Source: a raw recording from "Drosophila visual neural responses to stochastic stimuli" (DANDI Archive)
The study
The authors image motion-detection neurons in the optic lobe of living fruit flies during visual stimulation. They alter ion channel expression in single cell types to ask how input timing sets the speed tuning of direction-selective T4 (light-edge) and T5 (dark-edge) cells. T4 receives excitation from Mi1 and Tm3 and inhibition from Mi4 and the amacrine cell CT1.

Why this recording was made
It is one of many, covering manipulated flies and controls. By its label (T4T5_GC6f_CT1) this female is a genetic control: CT1 driver, no manipulation. T4 and T5 carry GCaMP6f, brighter when calcium rises; two-photon excitation at 930 nm. Left: fluorescence, fixed contrast. Right: dF/F against each pixel's 25th percentile in this clip, black -40.1% to white +454.1%, dim pixels damped. The clip covers 0 to 59.69 s (195 frames, about 0.31 s apart), only raw frames 1-780 of 12762, 4 averaged per frame, so fast events are blurred. Times assume 13 Hz; the series header says 3 Hz, taken as an error. Stimulus content and times, and scale, are not stored. Frames appear already motion-corrected (possible black margins and jumps); 1 px smoothing; no bleaching correction. Horizontal stripes or uniform flicker are probably stray stimulus light.

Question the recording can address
Does calcium signal in the labelled cells change during the clip and, if so, where and when?

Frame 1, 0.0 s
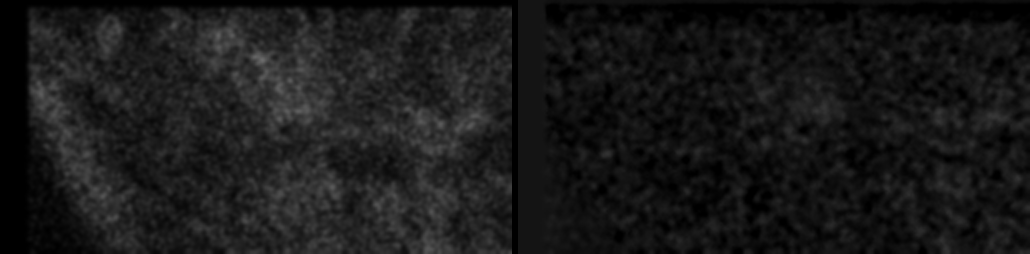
T4 and T5 cells carry the fly's first strongly direction-selective motion signals. T4 dendrites in the medulla compare timed input from neighbouring points in the visual field: excitation through Mi1 and Tm3, inhibition through Mi4 and CT1. T5 does the equivalent for dark edges in the lobula. Both send axons to the lobula plate, where four layers each collect cells preferring one of four directions. When a preferred edge crosses a cell's small receptive field, depolarization opens voltage-gated calcium channels and GCaMP6f brightens. In this control fly CT1's channels are unaltered, so the recording gives a reference for how T4 and T5 behave with normal CT1 input.

At this moment the population is close to rest. GCaMP6f is dim throughout, outlining a curved band of neuropil along one edge and broader diffuse patches that are probably bundled T4/T5 dendrites or terminals; a small ring near the top could be a cell body with the indicator excluded from its nucleus. I cannot assign layers from this view. The dF/F map sits near or slightly below baseline, with only a faint rise over the central upper patch and fine grain that looks like photon noise. No localized calcium response stands out, though weak resting activity could be hidden in that noise.

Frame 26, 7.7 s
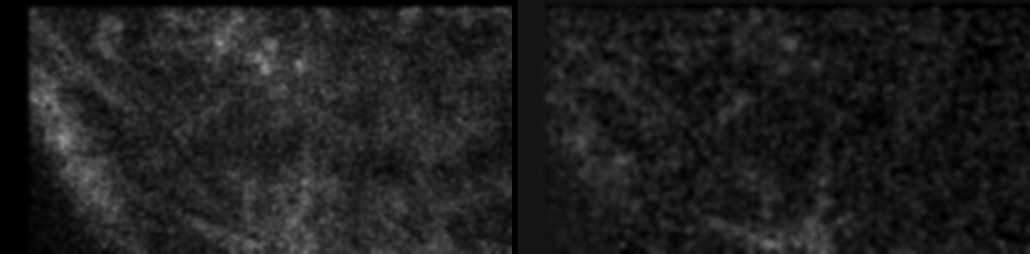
The T4/T5 population stays near rest for about seven seconds, with one exception: a single punctum in the upper central patch, probably a terminal or neurite, brightens briefly at 1.5 to 1.8 s and again, more slowly, from about 5 to 6.5 s, fading by 7.1 s. Repeated rises at one spot fit calcium entering a few neurites, spontaneously or with weak local input. At 2.2 s the brain moves, and the whole tissue shifts together and loses detail for one frame.

By 7.7 s activity is wider: the curved neuropil band brightens, several puncta stand out in the upper patch, and fine oblique fibres and lower-edge processes appear, while tissue on the far side stays near baseline. Unlike at 2.2 s, resting structures keep their form here, so calcium rising in connected arbors and axons is likelier than a change of focus, although a small shift is not excluded. The background also starts to lift slightly, even outside labelled tissue, as stray light would if the display were changing, so this first activity may be visually driven. Stimulus times are not stored, so I cannot yet call it a motion response.

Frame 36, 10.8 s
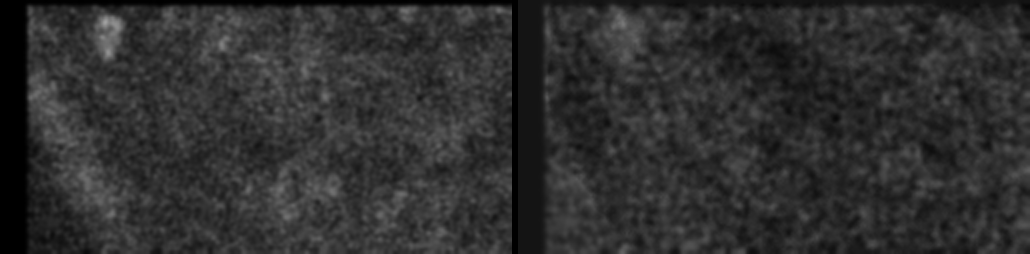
A small set of T4/T5 neurites probably has a calcium transient here, the clearest so far. Two neighbouring puncta in the upper central patch brighten between 7.7 and 8.0 s, peak at 8.3 s and fade smoothly to near baseline by about 10.5 s, keeping their outline throughout. A fast rise and slower decay in place fit brief calcium entry through voltage-gated channels, followed by clearance and GCaMP6f unbinding. The curved band rises with them, peaks near 8 s and settles over the next two to three seconds. Local visual input or spontaneous activity could drive both.

The lower-edge processes change shape from frame to frame, so they may belong to several neurites, or shift slightly in focus. The probable cell body near the top brightens more slowly, from 7.7 s to a peak near 10.5 s, while it stays in place. Calcium building up and clearing slowly in a soma is a plausible cause, since no general loss of structure accompanies it.

From about 9 s the background brightens almost evenly, including outside labelled tissue, and is halfway to its later level by 10.2 s. This is probably display light growing, so the fly may be watching its scene brighten.

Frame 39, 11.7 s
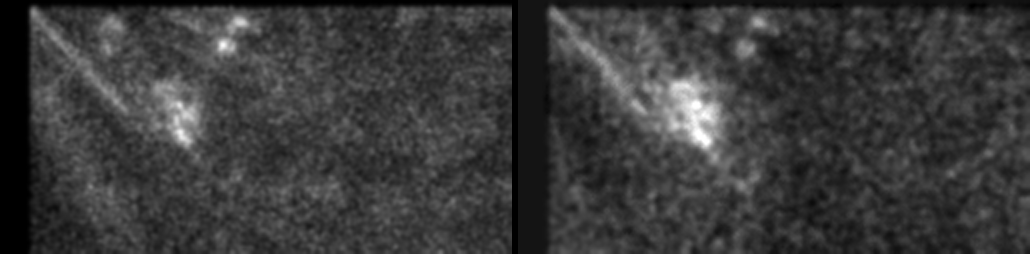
A compact cluster of T4/T5 neurites takes in calcium here, giving the strongest local signal so far. It sits between the curved band and the upper patch, is at baseline at 11.1 s, shows a branched texture at 11.4 s and is more than twice as strongly raised by 11.7 s, while most tissue farther away stays flat. A rise within about 0.6 s fits a few neighbouring arbors depolarized together and opening their calcium channels. It comes while stray display light is still climbing, at about two thirds of its full rise, so visual drive is probable.

A straight fibre running from the upper end of the curved band lights up with the cluster. It is probably an axon or small bundle of the same T4 or T5 cells, filling with calcium as its arbor does. A focal shift could also reveal it, but the probable soma neither moves nor dims and tissue on the far side keeps its structure. The pair of upper puncta brightens again in place, which supports my calcium reading of its earlier transient.

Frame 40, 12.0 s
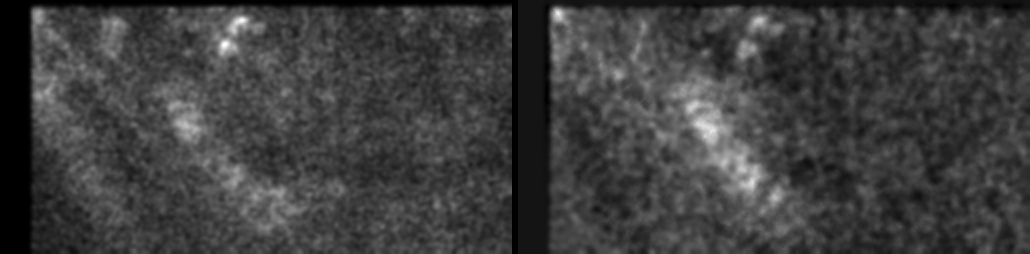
Activity passes along the T4/T5 neuropil from one group of arbors to the next. The compact cluster loses about a third of its rise while tissue further along the same diagonal goes from near baseline to its peak, so the signal now forms a band roughly parallel to the curved neuropil. The upper end of that curved band begins to brighten in the same frame. T4/T5 arbors are arranged retinotopically, so an edge crossing the visual field would depolarize neighbouring columns in turn, with calcium rising in newly driven arbors as it clears from the first ones.

This is now the likelier reading. The first cluster dims at its own site, at a rate GCaMP6f can follow, and most of its pattern is still recognizable. The straight fibre fades as its column falls silent, as the axon of those cells should. The upper pair of puncta brightens a little further in place, and tissue outside the active columns keeps its structure. A focal shift would have to imitate all of this in two neuropil regions. Which way the edge moves in the world cannot be told from here.

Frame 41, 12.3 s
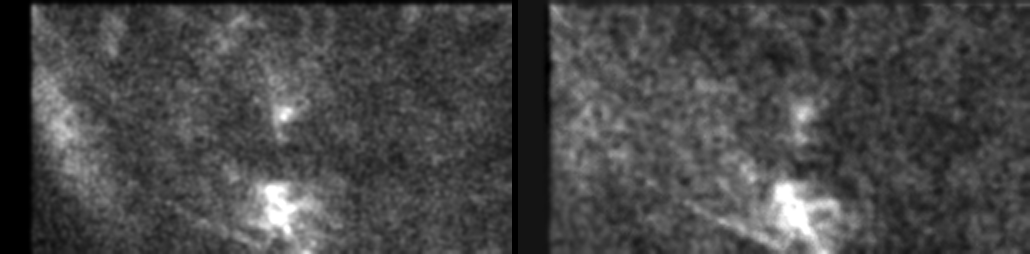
The wave of calcium reaches the lower T4/T5 arbors. A branched knot near the lower edge goes from near baseline to the top of the dF/F range (about 450%) within one 0.3 s frame, as expected if an edge strongly depolarizes the next columns and their voltage-gated channels open together. A spot above the knot rises at the same moment, and the upper end of the curved band reaches its peak, so both neuropil regions are being swept in the same direction.

Behind the front, calcium clears. The first cluster and the diagonal tissue each lose about half of their remaining rise in this frame, and the upper pair about two thirds. Loss at this rate is compatible with GCaMP6f: in hippocampal dendrites its signal after a short burst halves in roughly 0.3 s [PMC5138832]. A thin fibre beside the knot comes up with it, probably an axon of the newly active cells. The probable soma keeps its place. My idea of activity passing between neighbouring columns is therefore stronger, since each site peaks once, in order along the tissue.

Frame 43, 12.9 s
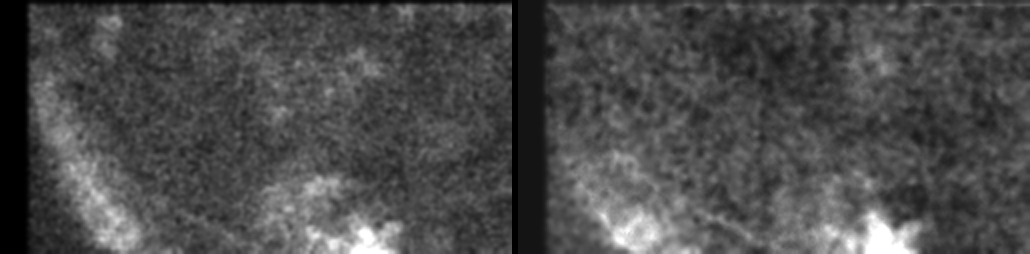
The same wave sweeps on through two T4/T5 neuropil regions in parallel. In the patchy tissue, activity spreads at 12.6 s from the knot to a second cluster along the lower edge, which peaks at 12.9 s as the first knot fades. In the curved band the peak moves from the upper end at 12.3 s to the middle at 12.6 s and the lower end at 12.9 s, each part brightening roughly two- to four-fold. Matching order in two separate neuropils is what retinotopic columns should show as an edge crosses the eye.

The thin fibre, which at 12.6 s runs from near the curved band to the knot, joins parts that are active together and then shortens as the front moves on. T4 fibres link their dendrites in medulla layer M10 to the lobula plate through the second optic chiasm [PMC6797552], so the curved band is probably M10 and the patches the lobula plate. Display light is nearly at its maximum, so a brightening edge, which T4 prefers, is probable. Other control flies from this dataset show a similar sweep at the same time after their recordings start, which chance movement through focus would not produce. A slight tissue shift is present but small.

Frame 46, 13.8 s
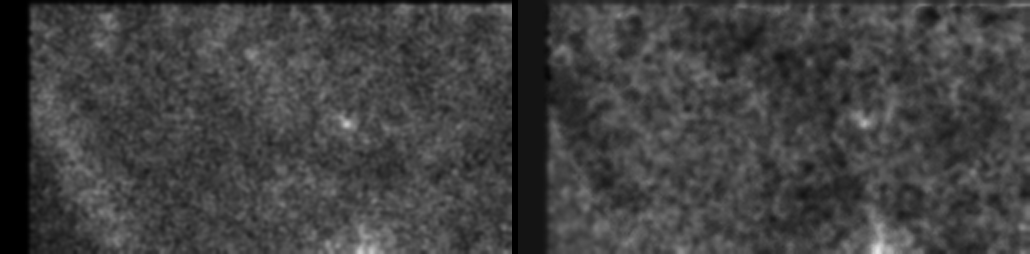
The T4/T5 arbors return toward rest as calcium clears in place behind the wave. The cluster at the lower edge keeps its position and forked outline while it falls to about a third of its peak between 12.9 and 13.8 s, losing roughly a quarter to two fifths of its rise in each 0.3 s frame. The lower end of the curved band falls on a similar course and is still slightly raised at 13.8 s, although added stray light makes it look dark in the dF/F map. Once the voltage-gated channels close, pumps and buffers remove calcium and GCaMP6f dims at about this rate.

The thin fibre is gone by 13.2 s, as expected once its cells have repolarized. Display light levels off at about the same time, so the edge has probably finished crossing the screen, leaving the fly facing a uniformly bright scene.

At 13.8 s a small punctum lights up mid-field within one frame, perhaps a terminal at a later column or a spontaneously active one.

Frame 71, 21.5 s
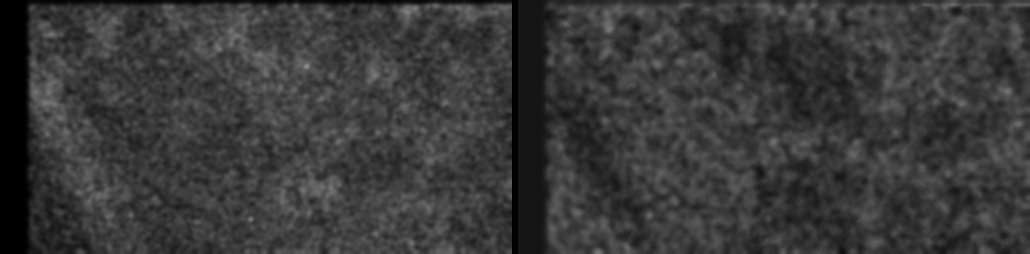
Most of the T4/T5 population rests under what is probably a steadily bright screen, with a few small sites active in turn. The lower-edge cluster fades slowly, and its last signal is gone by about 17 s. The mid-field punctum peaks at 14.5 s, stays at roughly half that level or more until 16.9 s and disappears near 19 s, always in the same place. That is far longer than GCaMP6f takes to decay, so calcium must keep entering this neurite.

At 17.2 s a small group of arbors in the lower central patch brightens clearly, then fades in place to baseline by 19.1 s. The upper end of the curved band is modestly raised from about 16.9 to 20.6 s, and a spot in the upper tissue rises from 19.1 s, peaks at 20.0 s and has mostly faded by 21.5 s. These signals are weak, local and unordered, unlike the sweep that came before, so they fit spontaneous activity or sustained local input better than an edge crossing the field. Resting structure is stable throughout. The background light holds its plateau until about 21 s and then begins to fall.

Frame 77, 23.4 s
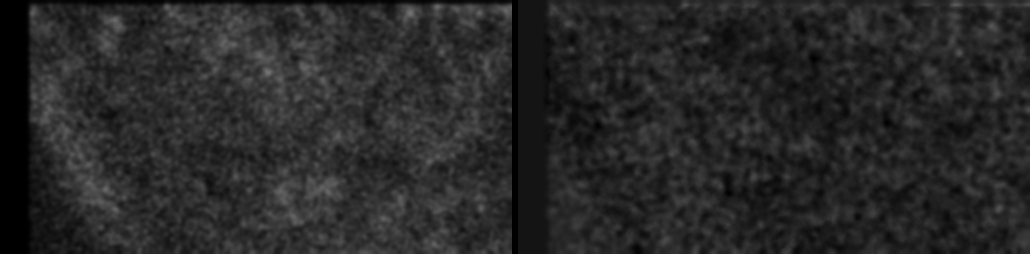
The T4/T5 population stays at rest here, with no local calcium rise that holds its place from frame to frame. The dF/F map dims steadily and almost evenly across the field, most visibly in the poorly labelled tissue between the curved band and the patches. Calcium clearing from T4/T5 arbors should instead lower the signal most where GCaMP6f is densest. The curved band and upper patch do the opposite: they start darker than their surroundings in the map, then blend in as the general haze fades and stand out better in fluorescence. Fading stray display light is therefore the likelier cause.

The dimming is gradual and still under way at 23.4 s, with about a third of the added light remaining. A dark edge slowly covering the screen would do this, whereas a sudden change of the whole display would not. If so, the columns in this plane are silent probably because the edge has not yet reached their small receptive fields.

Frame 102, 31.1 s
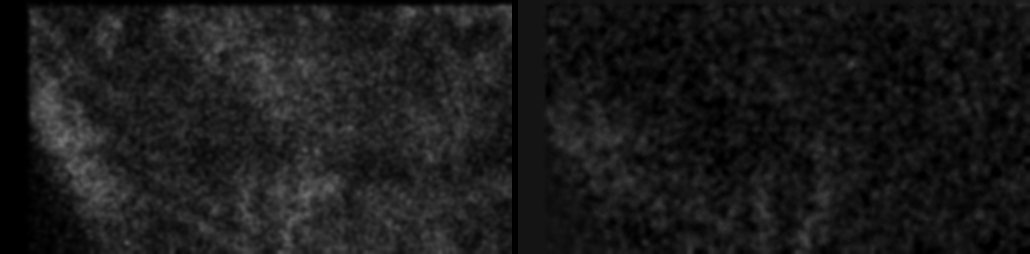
A second, weaker wave crosses the T4/T5 arbors as the display light finishes fading. The tissue between the curved band and the upper patch rises at 24.0 s, the diagonal tissue at 24.3 s, and the lower central patch and lower-edge cluster by 24.9 s, with an upper branch following at 25.2 s. The order matches the sweep at 11.7 to 12.9 s, but the patches reach only about a seventh to a quarter of the earlier rise, and the curved band barely changes. A dark edge moving the same way would explain this: T5 responds to brightness decrements and T4 to increments [PMC5582866], so a band made of T4 dendrites should stay nearly silent while T5 terminals in the lobula plate respond.

With the light back at its low level, the punctum in the upper patch builds up from 25.8 s and peaks strongly at 27.7 s with a straight fibre, then fades by 29.8 s. A forked arbor in the lower central patch follows at 29.8 s with two branches at 30.2 s, and the curved band rises modestly. Calcium entry in a few neurites is likely, since resting structures stay recognizable, but what drives it is unclear.

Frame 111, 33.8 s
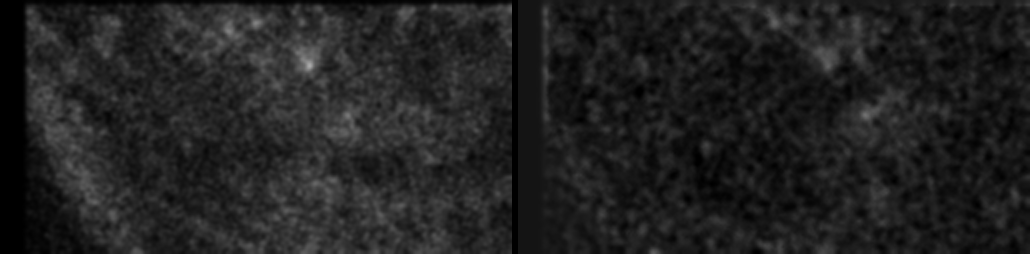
Activity shifts from the lower T4/T5 arbors to the upper patch. A lower central cluster brightens by 31.4 s and persists, slightly reduced, at 32.0 s while a separate narrow branch rises beside it; by 32.9 s both are well down. The upper part of the curved band is raised over the same time, peaks at 32.0 s and is back near baseline by 33.2 s. Brief calcium entry followed by clearance in several groups of neurites fits these courses.

The upper patch then takes over. The pair of puncta that was active at 8.3 s is raised again from 32.3 to 33.5 s, and a compact spot beside it, probably a terminal or neurite, climbs in place from 32.3 s to a strong peak at 33.5 s and dims at 33.8 s. Depolarization lasting more than a second could maintain its calcium. Resting structure is as stable here as anywhere in the clip, so a focal change is an unlikely cause, although oblique fibres at 32.0 s may reflect a small one.

At 33.8 s another branched arbor rises below the spot, as the background light begins a slight increase.

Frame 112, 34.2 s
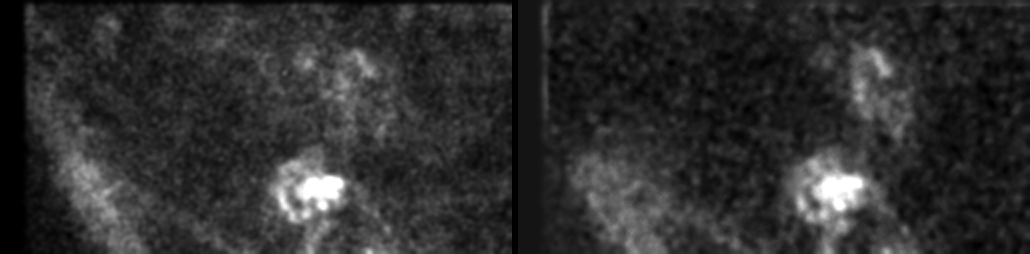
A new wave of strong depolarization enters the T4/T5 arbors. A compact arbor in the lower central tissue rises from near baseline at 33.8 s to the top of the dF/F range within one frame, with a lobed core, smaller loops and puncta, and a stalk running toward the lower edge. It looks like a neurite ending in a varicose arbor, though I cannot tell terminal from dendrite. Voltage-gated channels opening throughout the arbor would light it up this fast.

Several places respond in the same step: the lower end of the curved band, a hooked branch in the upper patch and, weakly, the lower-edge cluster. These are the regions that lit up last during the sweep at 11.7 to 12.9 s, so an edge travelling in the opposite direction would reach them first. Display light is again starting to climb, which suggests another bright edge entering the screen. The probable soma and far tissue keep their structure, so a focal shift is not needed. If the reading is right, the middle and upper columns should follow in order.

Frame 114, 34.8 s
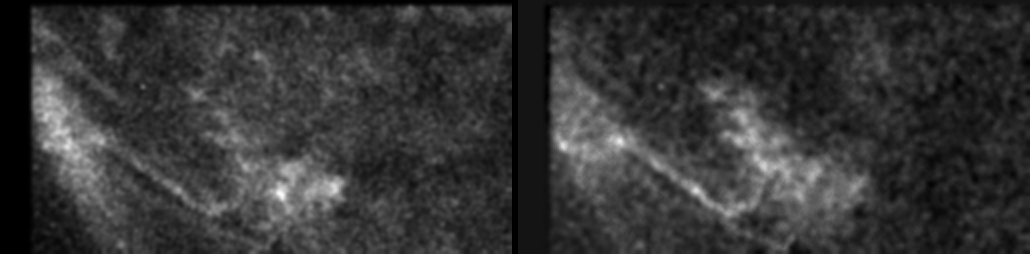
The wave moves up through the T4/T5 neuropils. The lobed arbor stays near its peak at 34.5 s, then loses more than half of its rise by 34.8 s while most of its pattern remains recognizable, as calcium clears from it. Activity meanwhile extends from the arbor into the diagonal tissue, which peaks at 34.8 s. In the curved band the peak moves from the lower end at 34.2 s to the middle at 34.5 s and the upper end at 34.8 s, so both neuropils are again swept together.

Fine fibres appear between the band and the arbor, and one hooks up into the arbor's near side. They are probably axons of the cells now active, joining matching columns: T4 fibres run between their medulla dendrites and the lobula plate [PMC6797552]. Their place advances with the front, which fits calcium filling each axon in its turn. A focal plane sliding through the tissue would also change which fibres are visible, but landmarks outside the active columns keep their structure. Strong, visually driven depolarization is therefore the likelier reading.

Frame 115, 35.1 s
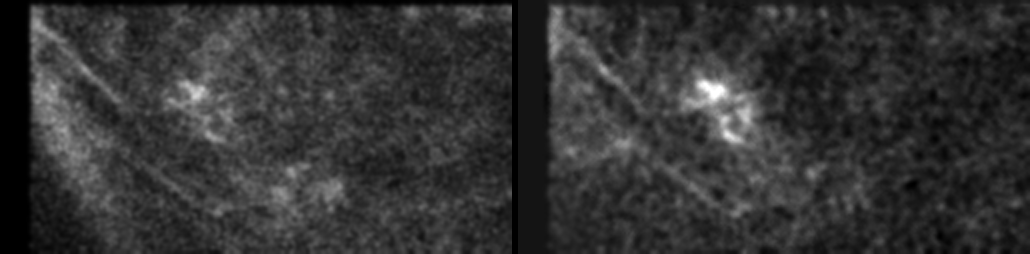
The wave reaches the upper columns. A knot at the upper end of the diagonal strip, only faintly raised at 34.8 s, goes to the top of the dF/F range in 0.3 s, with a looped branch below it. The lower arbor has fallen to about a seventh of its peak, and the upper end of the curved band has passed its maximum. The hooked fibre fades and a straight fibre above it sharpens, so the active axons too now belong to upper columns.

The order, from lower arbor to strip to upper cluster, reverses that of 11.7 to 12.9 s, in both neuropils and at a similar pace. A bright edge moving the opposite way explains this best, and the climbing display light supports a bright edge. Other control flies in this dataset show a sweep reversed in the same manner at this time, so the shared stimulus, not movement of one brain through focus, is the probable cause. Some sites care about direction: the spot that flared above the lower knot at 12.3 s hardly responds now, and the lower-edge cluster reaches under a quarter of its earlier rise, as direction-selective cells would.

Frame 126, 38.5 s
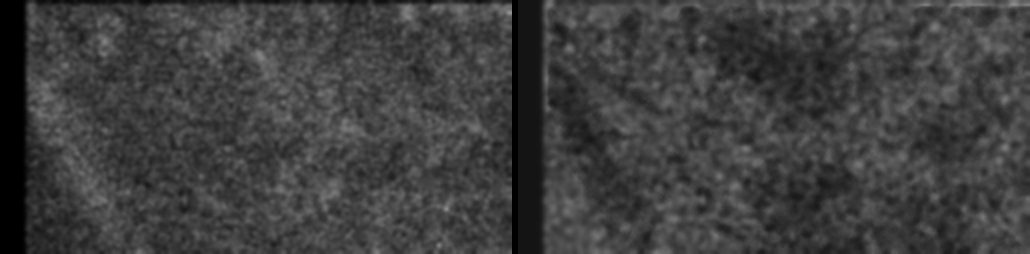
The wave leaves the field and the T4/T5 population returns to rest. Activity moves from the upper knot toward the upper end of the curved band, where two smaller spots, a hazy patch and a fine straight fibre are brightest around 35.7 to 36.0 s. The knot itself decays from 35.1 to 36.3 s, at first losing about a quarter to a third of its rise in each frame. So the change of form reflects calcium clearing behind the front while the last columns fill ahead of it. By 36.6 s little is left, and the curved band and broad patches have their resting appearance.

Stray light keeps rising after the wave has passed: halfway by about 36 s and full by about 38.2 s. The dF/F map brightens as a haze, most visibly in poorly labelled tissue, while the curved band and upper patch look darker, so this is not calcium. On the first sweep the columns here were active late in the brightening, and this time early. An edge entering from the opposite side of the screen would produce exactly that difference, and it explains why the final brightening brings no further response.

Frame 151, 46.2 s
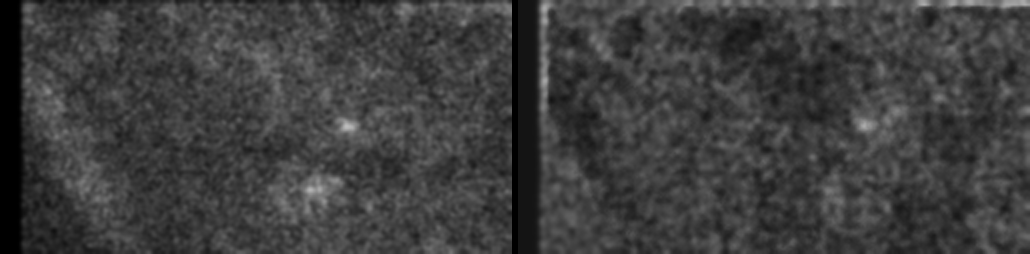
One T4/T5 arbor in the lower central tissue has a sustained calcium rise here. A faint spot at 40.9 s becomes a bright, forked arbor by 42.5 s, peaks at 43.1 s and stays above half its peak until about 45.5 s, with its main lobe and side branches in place. GCaMP6f decays within a few tenths of a second, so three seconds of signal needs continued or repeated calcium entry, as prolonged or repeated depolarization would give. The outline largely matches the arbor that flared at 34.2 s, so the same cells are probably active again.

The lower half of the curved band rises modestly at 42.5 s and falls with the arbor, and an upper branch does the same, so matching columns in both neuropils may share the drive. Resting structure does not change, which makes a lasting focal shift unlikely. By 46.2 s the arbor has lost about three quarters of its rise while its patch remains visible. Most of this happens under steady display light, so it is not a sweep like those before; a standing feature or spontaneous activity are both possible.

At 46.2 s a separate punctum above the arbor rises within one frame, just as the display light begins to fall.

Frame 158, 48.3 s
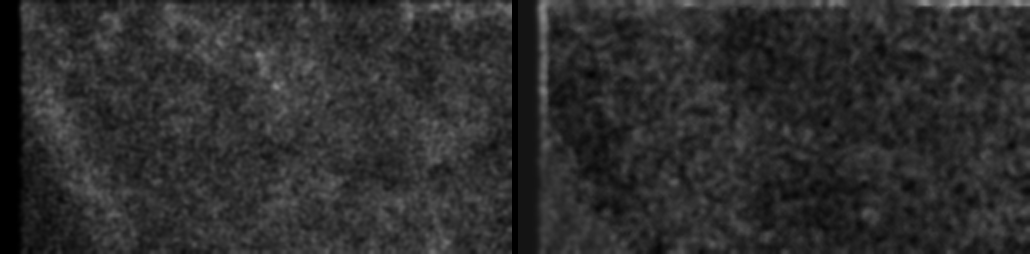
A weak wave crosses the T4/T5 arbors as the display light fades. The punctum in the mid-field leads at 46.2 s, the lower central patch brightens again at 46.5 s, the diagonal tissue peaks at 47.1 s with the cluster above it, which stays raised to 47.7 s, and a small site at the upper margin comes up at 47.7 s. The order, from lower to upper, repeats the sweep at 34.2 to 35.7 s, but outside the punctum the rises are several times smaller and the curved band does not follow. A dark edge moving in that same direction would do this, driving mainly T5, while T4 dendrites in the band have little to respond to.

Each site dims within a few frames, as expected when calcium clears behind the front. The lower patch and its surroundings then look dark in the dF/F map, because residual stray light raises the poorly labelled tissue relative to dense neuropil; nothing suggests that the patch left the focal plane. By 48.3 s about half of the added light has gone and no local response remains.

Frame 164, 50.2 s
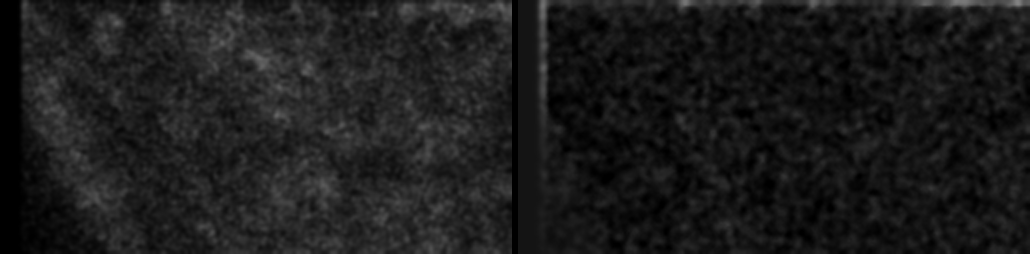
The T4/T5 population stays at rest, with no arbor showing a local calcium rise that holds across frames. The dF/F map darkens steadily and almost evenly, continuing the fade that began near 46 s and reaching its floor by about 50 s. Calcium clearance should fall most in densely labelled neuropil, but the curved band and patches begin darker than their surroundings in the map and then blend in, as they did during the fade of 21 to 25 s. This again points to display light being removed gradually, as by a dark edge covering the rest of the screen.

The columns in this plane answered early in this fade, at 46.2 to 47.7 s, and are silent for the rest of it. Small receptive fields explain that: T4 and T5 respond while an edge crosses their own patch of the visual field and ignore light changing elsewhere.

As the haze clears, the curved band, upper patch, probable soma and lower central patch stand out better in place, at resting brightness, showing that the tissue has not moved away.

